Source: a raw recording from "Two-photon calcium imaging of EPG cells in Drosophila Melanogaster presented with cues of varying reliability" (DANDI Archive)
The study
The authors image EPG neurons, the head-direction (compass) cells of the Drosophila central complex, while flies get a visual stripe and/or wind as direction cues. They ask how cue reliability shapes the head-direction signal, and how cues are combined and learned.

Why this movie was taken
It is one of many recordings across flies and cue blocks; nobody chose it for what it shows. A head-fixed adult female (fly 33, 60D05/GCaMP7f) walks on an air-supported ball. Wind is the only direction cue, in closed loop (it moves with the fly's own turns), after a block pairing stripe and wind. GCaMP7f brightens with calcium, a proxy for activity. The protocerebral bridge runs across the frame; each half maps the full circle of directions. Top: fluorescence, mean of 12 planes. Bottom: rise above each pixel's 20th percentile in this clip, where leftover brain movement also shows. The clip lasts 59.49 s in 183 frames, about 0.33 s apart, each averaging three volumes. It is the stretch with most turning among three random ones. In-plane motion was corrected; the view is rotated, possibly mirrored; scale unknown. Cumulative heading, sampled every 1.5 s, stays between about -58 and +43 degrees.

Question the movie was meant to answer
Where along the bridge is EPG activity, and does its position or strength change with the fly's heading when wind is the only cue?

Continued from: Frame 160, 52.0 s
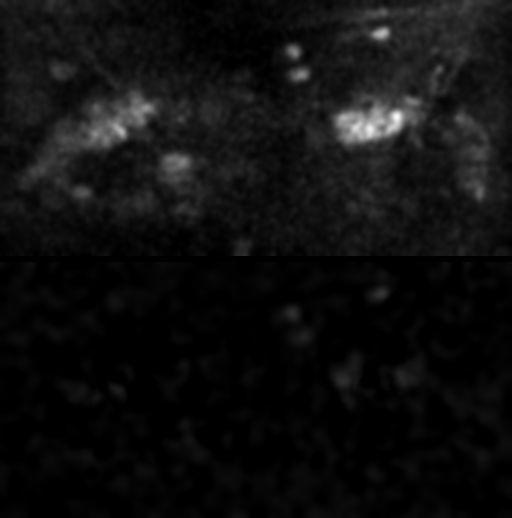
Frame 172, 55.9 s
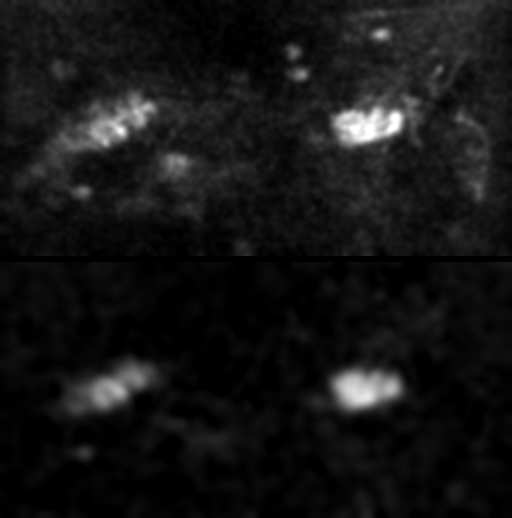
The EPG compass rests at a low level, then restarts near where its weak bump lay and swings across the bridge. Through 54.3 s only faint patches flicker above the 20th-percentile baseline, but against their lowest earlier levels the middle glomeruli of both halves stay raised, so the bump is weak rather than absent. Heading holds between -12 and -14 degrees from 51.0 to 54.0 s, consistent with a stored heading estimate, though steady wind could also hold it.

Calcium rises in both halves at 54.6 s, in the middle of one and on the midline side of the other. Both copies grow strongly by 55.2 s, with a slight lean toward the midline in one half and outward in the other, the direction of the first surge. By 55.9 s that lean has reversed: a tail reaches farther out in the first half and the other copy strengthens toward the midline.

Heading rises to -5 degrees at 55.5 s, which fits the reversal; the early lean may be a small turn between samples or simply growth in place. Renewed walking with turning probably supplies the drive. Some off-bridge spots raised during the lull fade as the bump grows, so a general signal gain is unlikely.

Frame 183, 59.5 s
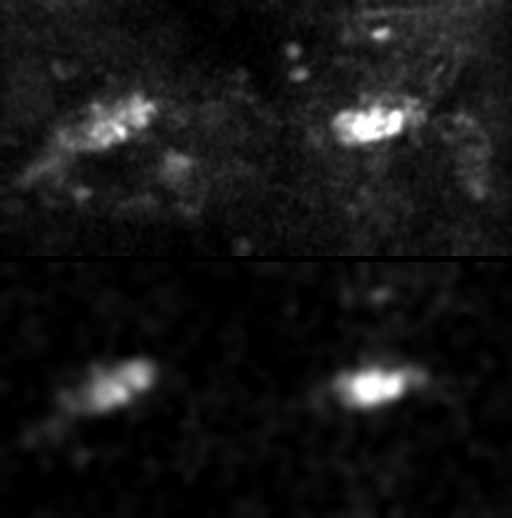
The EPG bump stays strong while swinging twice around one heading range. By 56.5 s activity in one half has withdrawn to lateral axons, and the separate site nearest the midline lights up in the other. Both copies have shifted opposite to the first surge; by 57.5 s they are back, and by 58.2–58.8 s out again. The last swing, in the first-surge direction, revives axons at the midline-facing end of one half, while the other loses its midline site and gains a lateral tail.

The second outward swing matches a 40-degree turn, from +3 degrees at 57.0 s to +43 at 58.5 s. The first is as large on the bridge but has only an 8-degree net change around it, so a brief turn between samples is probable. Opposing PEN inputs probably drive these swings. A faint far-lateral tail in the first half at 59.5 s has no clear match; trailing calcium or a focus change could explain it.

Across the clip, bump position follows heading (correlation about 0.7 in size, calcium read 0.3 s after heading), and the bump is stronger when the fly turns, with wind always the only external cue. Because wind moves with the fly's turns, wind's contribution cannot be separated from self-motion.

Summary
EPG neurons carry the fly's heading estimate as a bump of activity, read in the bridge as two copies, one per half. In other work, recurrent excitation and inhibition sustain the bump, PEN neurons rotate it during turns (PMC5440168), and sensory cues anchor it. Here both copies usually shifted the same way along the bridge, as expected for one bump (correlation about 0.7 between halves when active).

Activity was weak at first, surged and travelled at 5.6–6.2 s as the fly made its first turn, reversed by 7.8 s, and faded by 12.1 s. It stayed weak while heading was fixed near -33 degrees, reactivated at 19.6 s and swung back and forth until about 25 s. It reached its furthest point in the first-surge direction at 29.1–31.4 s, held near it while heading stayed near -57 degrees, and returned at 38–39 s as the fly turned back. Fades at 43–44 s and 48–52 s were each followed by a restart, at about 46 s and 55 s, and the bump was strong and swinging to the end. The apparent silences are partly a baseline effect: a bump at about a third of full strength remained.

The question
Where: activity occupied a middle stretch of each half, from lateral-to-middle glomeruli to those nearer the midline in one half, and from near the midline outward in the other, reaching far lateral at 29.1 s.

Position changed with heading: bump position and the 40 heading samples correlate at about 0.7 in size, best with calcium read about 0.3 s later, against at most 0.46 when the samples are shifted in time. Falling heading values go with the first-surge direction. Extrapolated, a full turn would carry the bump across roughly one half-bridge, near the expected map. Some swings (22.2, 47.4, 56.5 s) exceed the recorded net turn.

Strength went with turning (rank correlation 0.70): on average, intervals with under 4 degrees of turning had about 60% of the signal of those with 10 degrees or more. Walking speed is not given, and brain movement may add a little, since tissue off the bridge showed a weaker relation. Closed-loop wind and self-motion change together, so the movie does not show that wind causes either relation; in other work the bump tracks turns even in darkness (PMC5440168).

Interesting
1. The quiet compass seems to store heading. During pauses in turning the weak bump lay in different places: most lateral in one half at 0–4.5 s (near 0 degrees), nearer the midline at 13–18 s (-33), and farthest along at 31.5–36 s (-57). This argues against one favoured resting position. Slow calcium clearance or a baseline change could contribute. Confidence is moderate. Test: longer pauses with wind off, and a red structural marker.

2. Some swings had no matching net turn, clearest at 47.4–48.4 s, when the bump came back while heading drifted the other way. Either the fly turned briefly between samples or the bump left the true heading and was corrected, perhaps by wind. Confidence that the mismatch is more than coarse sampling is low. Test: align with full-rate heading, and compare wind on and off.

3. The copies were sometimes unequal (37.3, 40.9 s), perhaps from uneven GCaMP7f expression or different drive to EPG cells serving each half. The imbalance is fairly certain, its cause is not. Test: normalise to a co-expressed marker and compare flies.

